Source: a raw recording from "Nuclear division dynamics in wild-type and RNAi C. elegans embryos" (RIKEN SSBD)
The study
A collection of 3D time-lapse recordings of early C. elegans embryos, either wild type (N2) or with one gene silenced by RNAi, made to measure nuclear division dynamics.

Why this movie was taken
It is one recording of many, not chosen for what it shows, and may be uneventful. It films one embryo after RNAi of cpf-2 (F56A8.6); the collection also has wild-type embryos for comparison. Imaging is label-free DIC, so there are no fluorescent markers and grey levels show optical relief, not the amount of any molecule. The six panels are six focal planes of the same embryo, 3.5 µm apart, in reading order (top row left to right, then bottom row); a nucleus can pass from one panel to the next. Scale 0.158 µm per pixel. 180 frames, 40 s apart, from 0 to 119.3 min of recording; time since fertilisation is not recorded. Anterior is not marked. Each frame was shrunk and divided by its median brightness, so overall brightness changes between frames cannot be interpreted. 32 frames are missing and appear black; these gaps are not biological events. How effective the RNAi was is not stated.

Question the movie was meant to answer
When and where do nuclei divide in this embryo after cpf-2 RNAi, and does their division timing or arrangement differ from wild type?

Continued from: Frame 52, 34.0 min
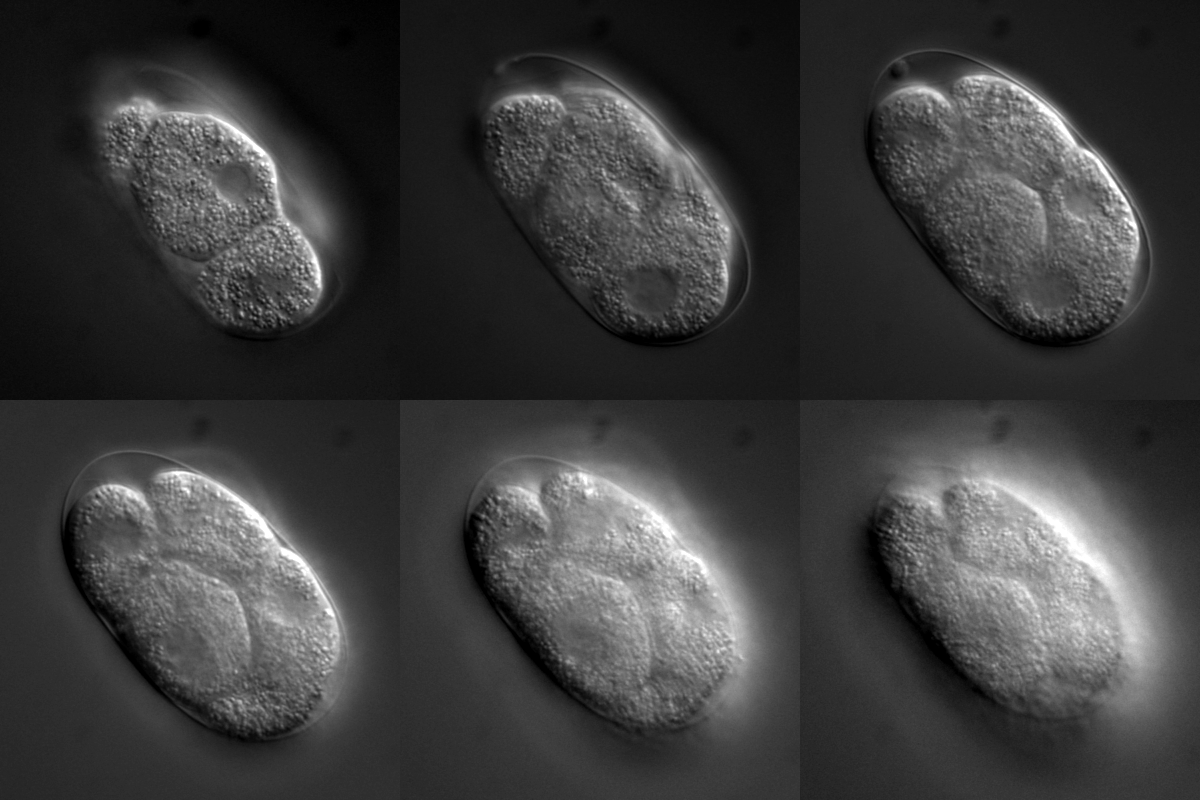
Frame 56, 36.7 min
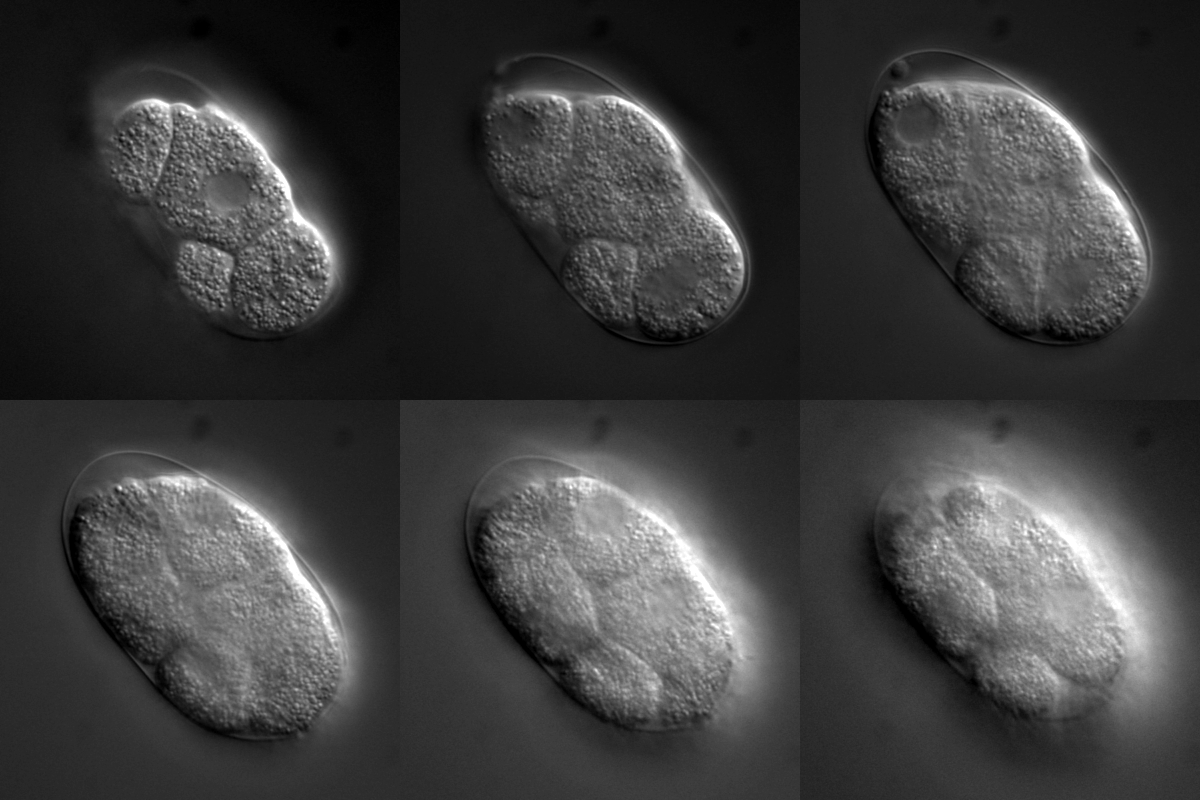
EMS has divided along the embryo's long axis, making this a seven-cell embryo and confirming the mitotic entry suspected at 34.0 min. EMS stretched along the ventral side between 34.7 and 35.3 min. By 36.0 min a partition cut off a posterior cell against P2, presumably E, leaving the anterior cell, MS. E also wedges up into the top plane, where a new cell appears beside P2 from 35.3 min. In wild type, Wnt and MES-1/Src signals from P2 orient the EMS spindle toward this contact; the division axis here fits that, though DIC cannot show the signalling.

The ABa daughters have meanwhile flattened together, closing their anterior cleft as cortical tension probably relaxed after cytokinesis. Their nuclei, like that of the upper ABp daughter, are now smooth and enlarged, so these cells are in interphase.

P2 is still undivided. Its nuclear rim has softened by 36.7 min, possibly marking mitotic entry. EMS followed the AB daughters by roughly 2–3 min, so the order still resembles wild type.

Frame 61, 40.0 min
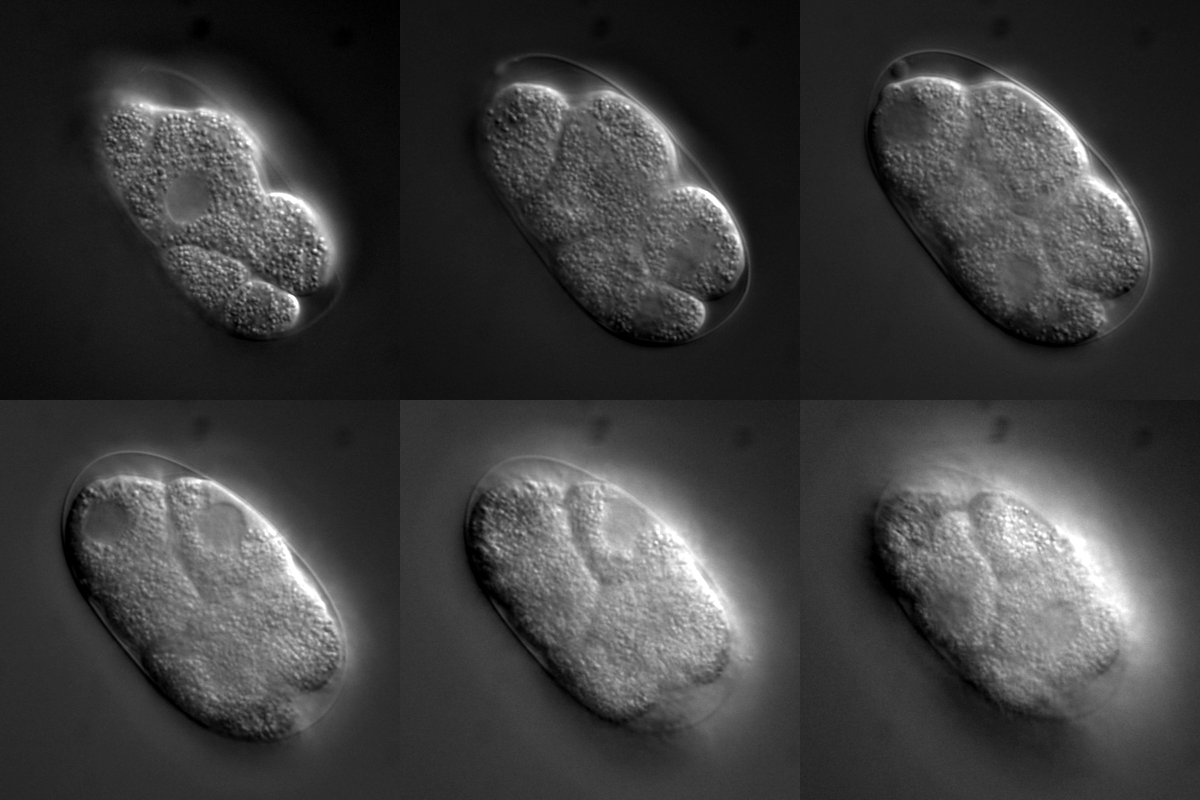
P2 has divided, bringing the embryo to the eight-cell stage and confirming the mitotic entry suspected at 36.7 min. Its softened clearing stretched by 38.0 min, as expected of a forming spindle. A furrow then bit into the free posterior cortex at 38.7 min and deepened quickly, so that by 40.0 min two lobes were separated in most planes. Ingression from the exposed side suggests another lopsided ring, perhaps favoured by the lack of neighbour contact there.

The smaller ventral daughter lies against E and is presumably P3; the larger dorsal one, beside the ABp daughters, is presumably C. In other work, P2's division axis is cued by its contact with EMS, where MES-1 sits (PMC11030239), which leaves the germline cell next to the gut precursor; the arrangement here fits that, though DIC cannot show the signal. P2 cleaved about 3 min after EMS, keeping the normal order without an obvious cpf-2 defect.

E now shows a round re-formed nucleus. The AB granddaughters remain in interphase: their nuclei are still large and smooth, and that of the upper ABp daughter has moved ventrally toward E. The anterior cleft between the ABa daughters has reopened, probably through cell rearrangement or renewed cortical tension, not division.

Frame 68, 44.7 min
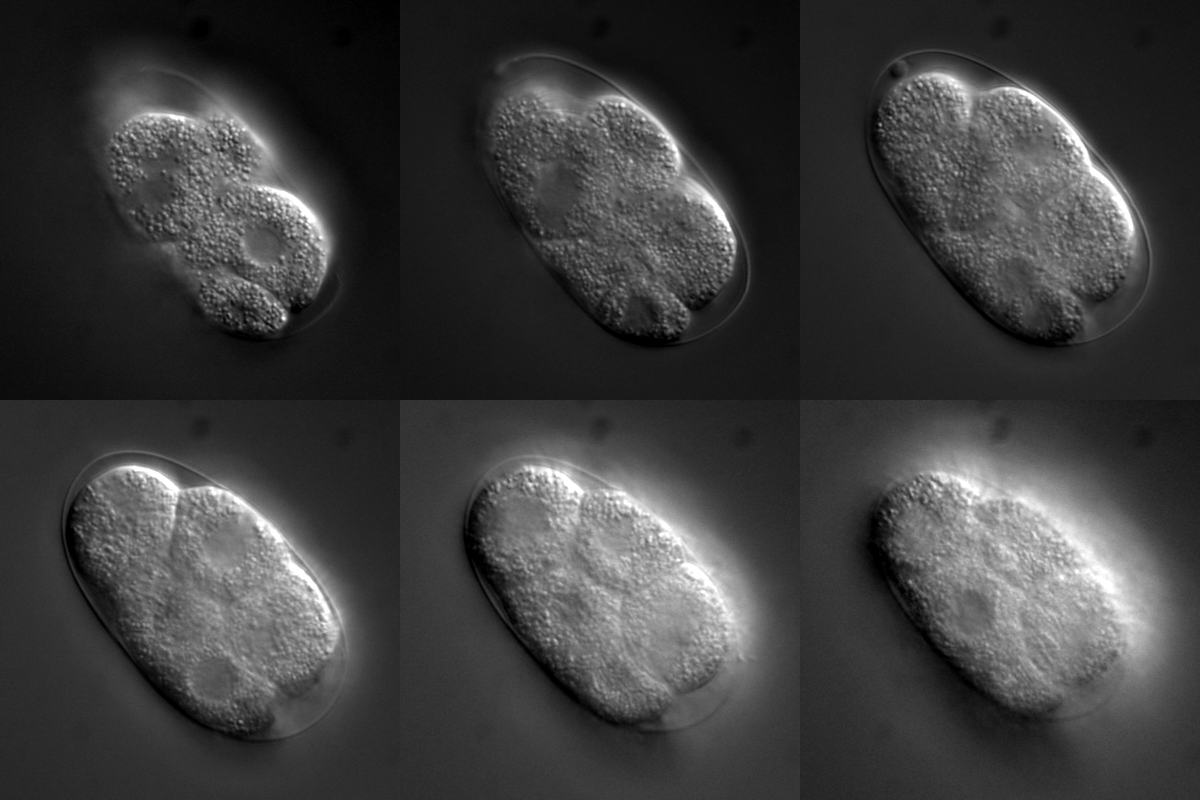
The embryo is still at eight cells, but its AB granddaughters now seem to be approaching or entering mitosis, while the cells rotate together around the long axis. The upper ABp daughter's nucleus, still smooth at 42.7 min, is ragged by 44.7 min, and the ABa daughters' nuclei have softer outlines. This suggests late prophase or breakdown about 14 min after the previous round, giving no clear sign of a cpf-2 delay; defocus could also blur these rims.

C instead has a newly re-formed, growing nucleus that rises into the top plane, and E's is round and distinct, as expected for recently divided cells.

The movements form one pattern: C's nucleus and that of the deep ABp daughter rise, the upper ABp nucleus moves ventrally then deeper, and E sinks. That supports a whole-embryo roll rather than independent migrations. The presumed polar body stays put, so the cells are probably rolling inside the shell. In other work, mounting compression and chiral cortical flow can both rotate embryos.

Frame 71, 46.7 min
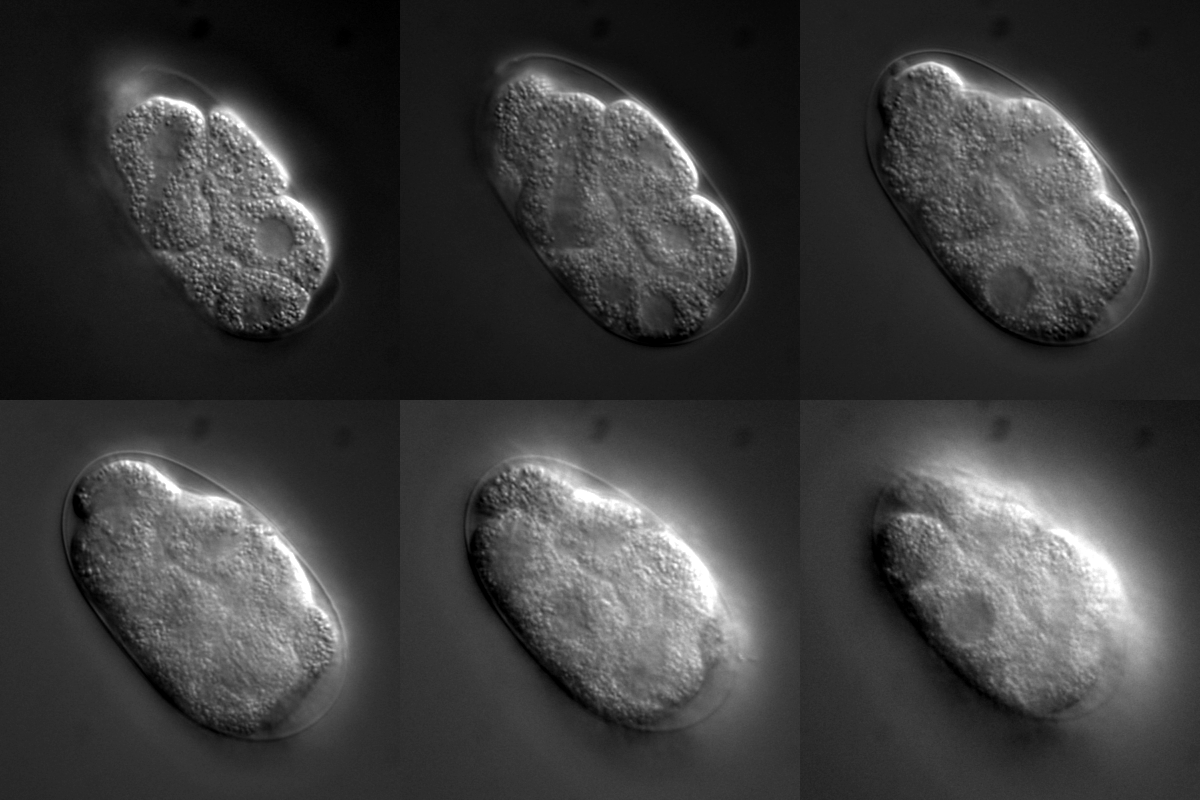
The AB granddaughters are now in mitosis, supporting the earlier suspicion of nuclear breakdown, while the EMS and P2 descendants stay in interphase. In the upper AB cell, the ragged clearing stretched from 45.3 min into a long granule-free band by 46.0–46.7 min. This is the expected look of an anaphase spindle pushing yolk aside, here roughly along the embryo's long axis.

At the anterior, the deeper AB cell changed shape between 46.0 and 46.7 min. A rounded lobe now projects beside the presumed polar body, with indentations on both flanks in the middle planes, so a cytokinetic furrow is probably forming. The other AB cells' clearings are diffuse and their stage uncertain; no new partition is clearly complete.

C and the other posterior cells keep round nuclei, preserving the AB lead. Anaphase comes about 13–14 min after the previous AB round, giving no clear cpf-2 delay. The cleft now opening between upper anterior cells probably reflects mitotic rounding, with some continued roll.

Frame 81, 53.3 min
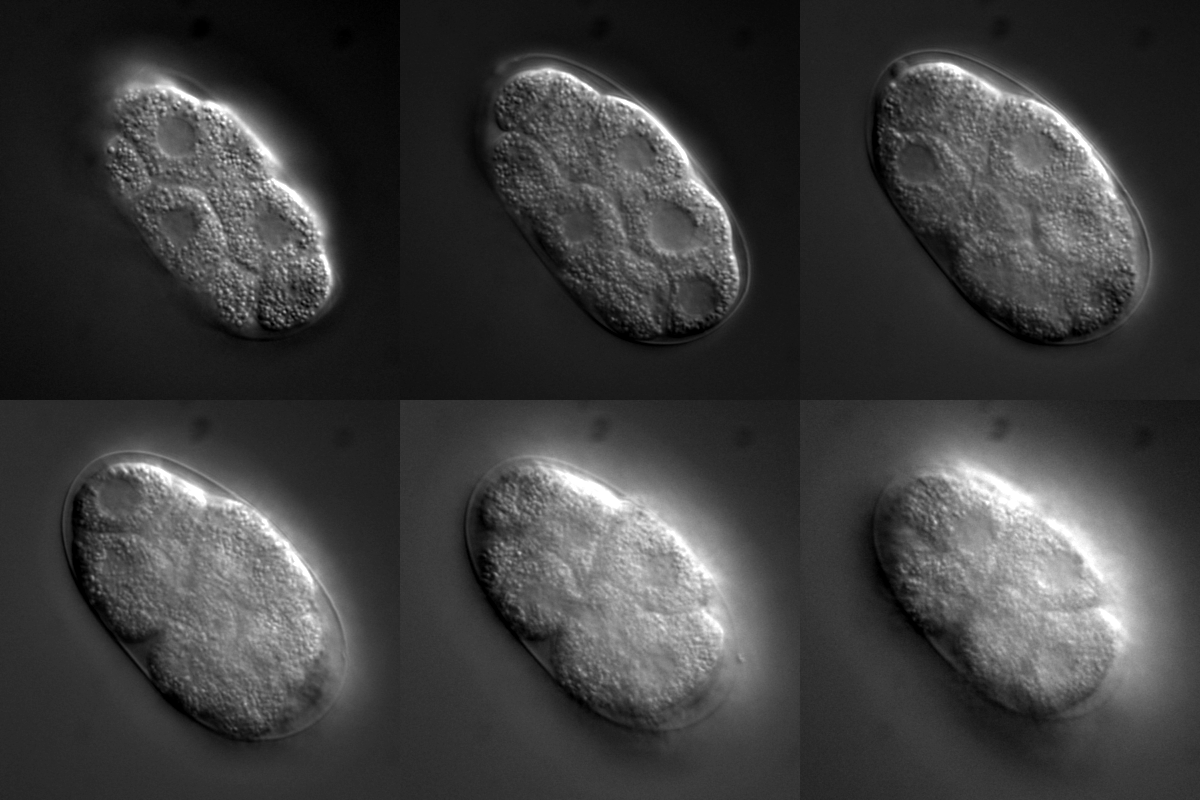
The AB lineage has completed its division, giving roughly 12 cells, and E and MS are now in mitosis. The anaphase AB cell was split by 48.0 min into anterior and posterior daughters with small re-formed nuclei. New partitions also separate the deeper anterior cells. The AB daughters' nuclei then grew round and smooth, so these cells are back in interphase; about 14 min since the previous AB cleavages shows no clear cpf-2 delay.

The presumed E cell rounded up at 50.0–51.3 min, its nucleus was ragged by 52.7 min, and by 53.3 min only a broad clear zone was left in the cell, as expected of a spindle. A deep mid-embryo nucleus, probably that of MS, faded slightly earlier, between about 51 and 52.7 min, though defocus contributes. The ventral notch that opened in the deeper planes at 52.7–53.3 min could be mitotic rounding or an early furrow; the cleft on the opposite flank instead lies between two interphase AB cells. C and presumed P3 keep distinct nuclei, preserving the lineage stagger, which fits wild-type order.

One anterior AB nucleus rose two or three planes after 48 min, so rolling or rearrangement continues.

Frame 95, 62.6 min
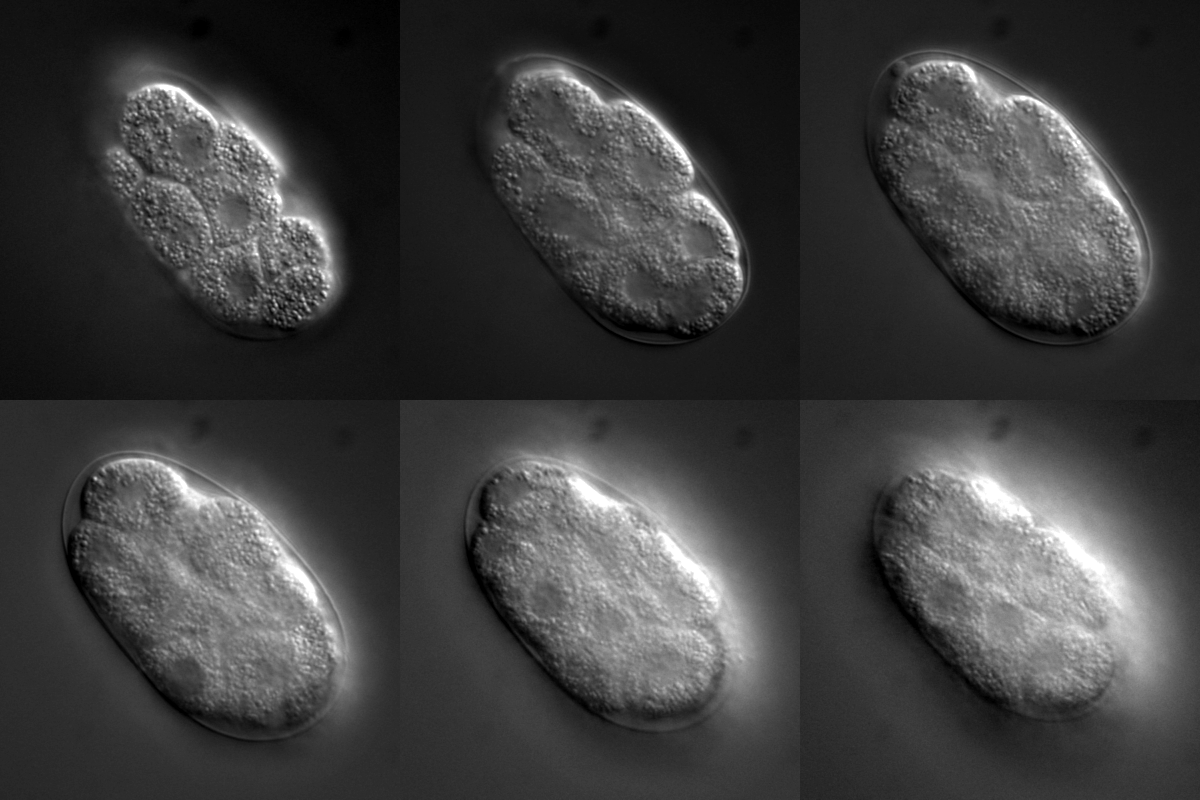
The AB lineage is entering another synchronous mitosis after the EMS descendants and C divided, leaving about 15 cells. By 54.0–54.7 min a partition had cut off a small posterior cell with a re-forming nucleus, so the presumed E cell had probably divided. Round nuclei in the deep central cells by 58.0 min fit a completed MS division too, though their identities are uncertain.

C followed. Its large nucleus had given way to an elongated clearing by 58.0 min, probably its spindle, and by 61.3 min two smaller nuclei lay in separate cells.

Several anterior AB nuclei, still rimmed at 61.3 min, became ragged, spreading clearings by 62.6 min, indicating nuclear envelope breakdown, while the clefts between these cells fit mitotic rounding. That is about 17–18 min after the last AB breakdown, up from 14–15; wild-type AB cycles also lengthen, so this is no clear cpf-2 delay. Presumed P3, at the posterior end, joins in: its large nucleus was still round at 61.3 min but irregular and drawn out by 62.6 min, so the germline cell is probably entering mitosis too, some 23 min after P2 cleaved.

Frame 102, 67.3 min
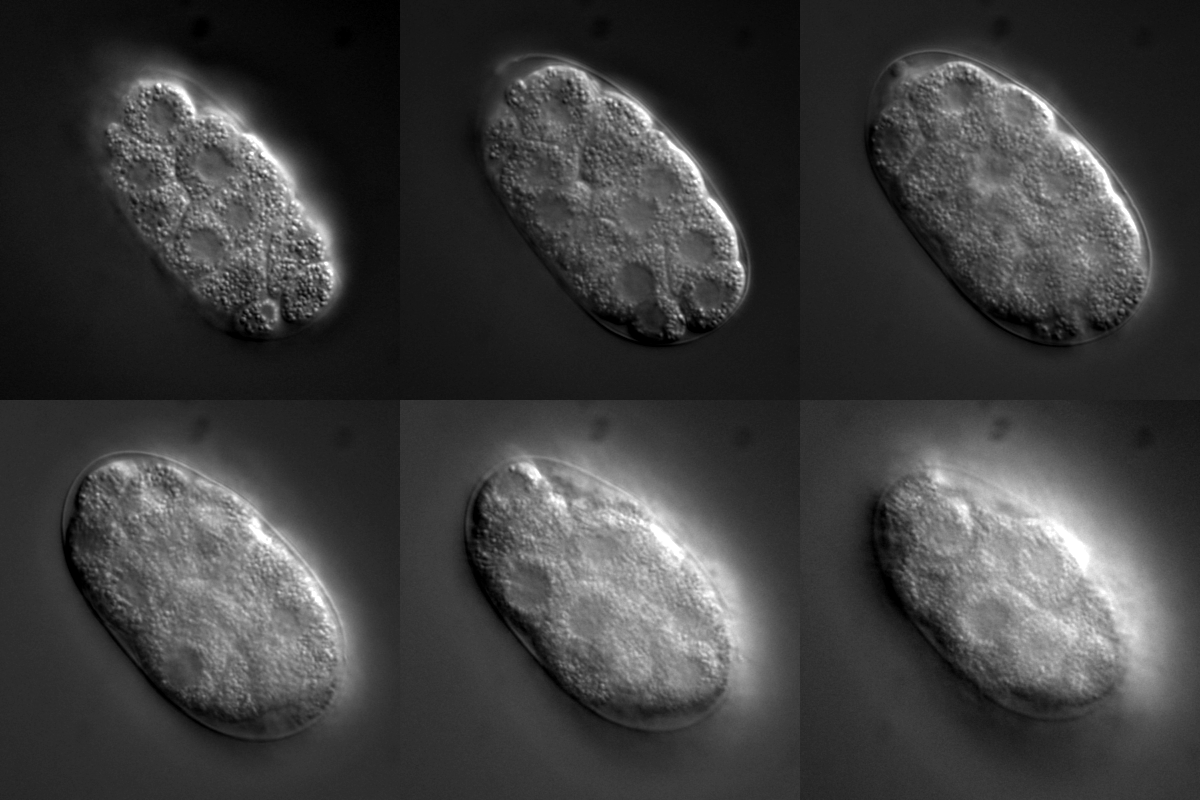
The AB lineage has completed the mitosis that was starting at 62.6 min, and presumed P3 has divided very unequally at the posterior end. Among the anterior cells, furrows had subdivided the broad rounded profiles by about 64–65 min. Compact nuclei then re-formed and became smooth discs by 66.0–67.3 min, so these daughters are in interphase. If every AB cell divided, the embryo now has roughly 24 cells, but six planes do not allow a full count.

P3's stretched clearing lay obliquely in its cell at 63.3 min, as expected of a spindle, and by 65.3 min deep clefts had cut off a tiny cell at the ventral side of the tip from a larger sister beside it. Both then rebuilt nuclei, the sister's appearing by 66.0 min. Their sizes and positions fit P4, the germline founder, and D, its somatic sister. The larger round nucleus next to presumed D belongs to a C daughter, still in interphase. AB took about 4 min from envelope breakdown to re-formed nuclei, and P3 divided together with this AB round as in wild type, so there is still no obvious cpf-2 defect.

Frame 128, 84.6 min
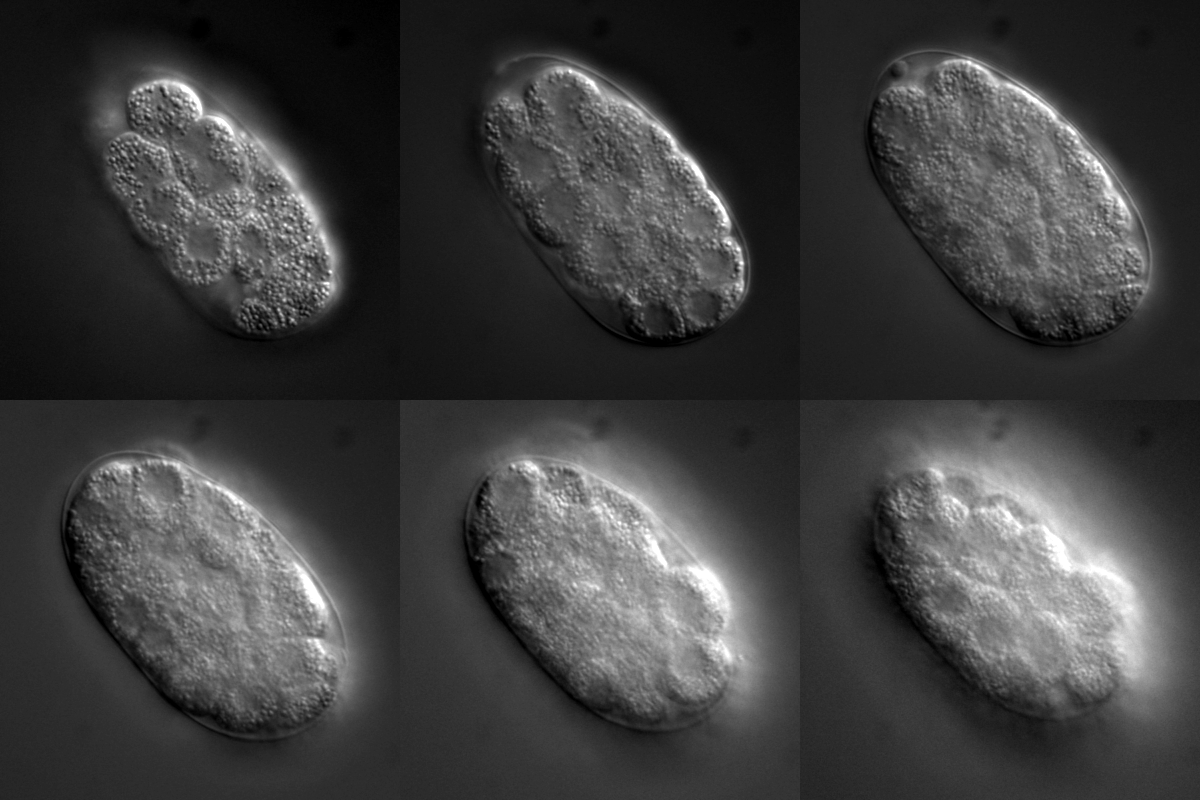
The AB lineage has spent most of this interval in a longer interphase and is now entering its next mitosis, while mesodermal and C cells divided in between. Superficial AB nuclei stayed large, smooth and rimmed through 76–82 min. By 84.6 min several have become ragged clearings and the most anterior one is no longer distinct, while the cells round up and deep clefts separate them, consistent with nuclear envelope breakdown. That is about 20–22 min after the previous breakdown, up from 17–18. Wild-type cycles lengthen similarly as cells become smaller, so this is no clear cpf-2 delay.

Two deep ventral cells, probably the MS daughters, had rounded into large smooth-outlined profiles by 74–76 min and their nuclei became hard to make out. Pairs of smaller clearings lay in this region by about 81–82 min, so they have probably divided, about 22–28 min after MS did, though these planes are blurred.

Posteriorly, a presumed C daughter has probably divided: its large nucleus became an elongated clearing by 82.0 min and was replaced by a smaller round one by 84.6 min. Rounded lobes in deeper planes may be another division. Presumed P4 and D still appear undivided at the tip, fitting their slow cycles.

In wild type, the E daughters ingress around this stage, but these planes do not let me confirm it.

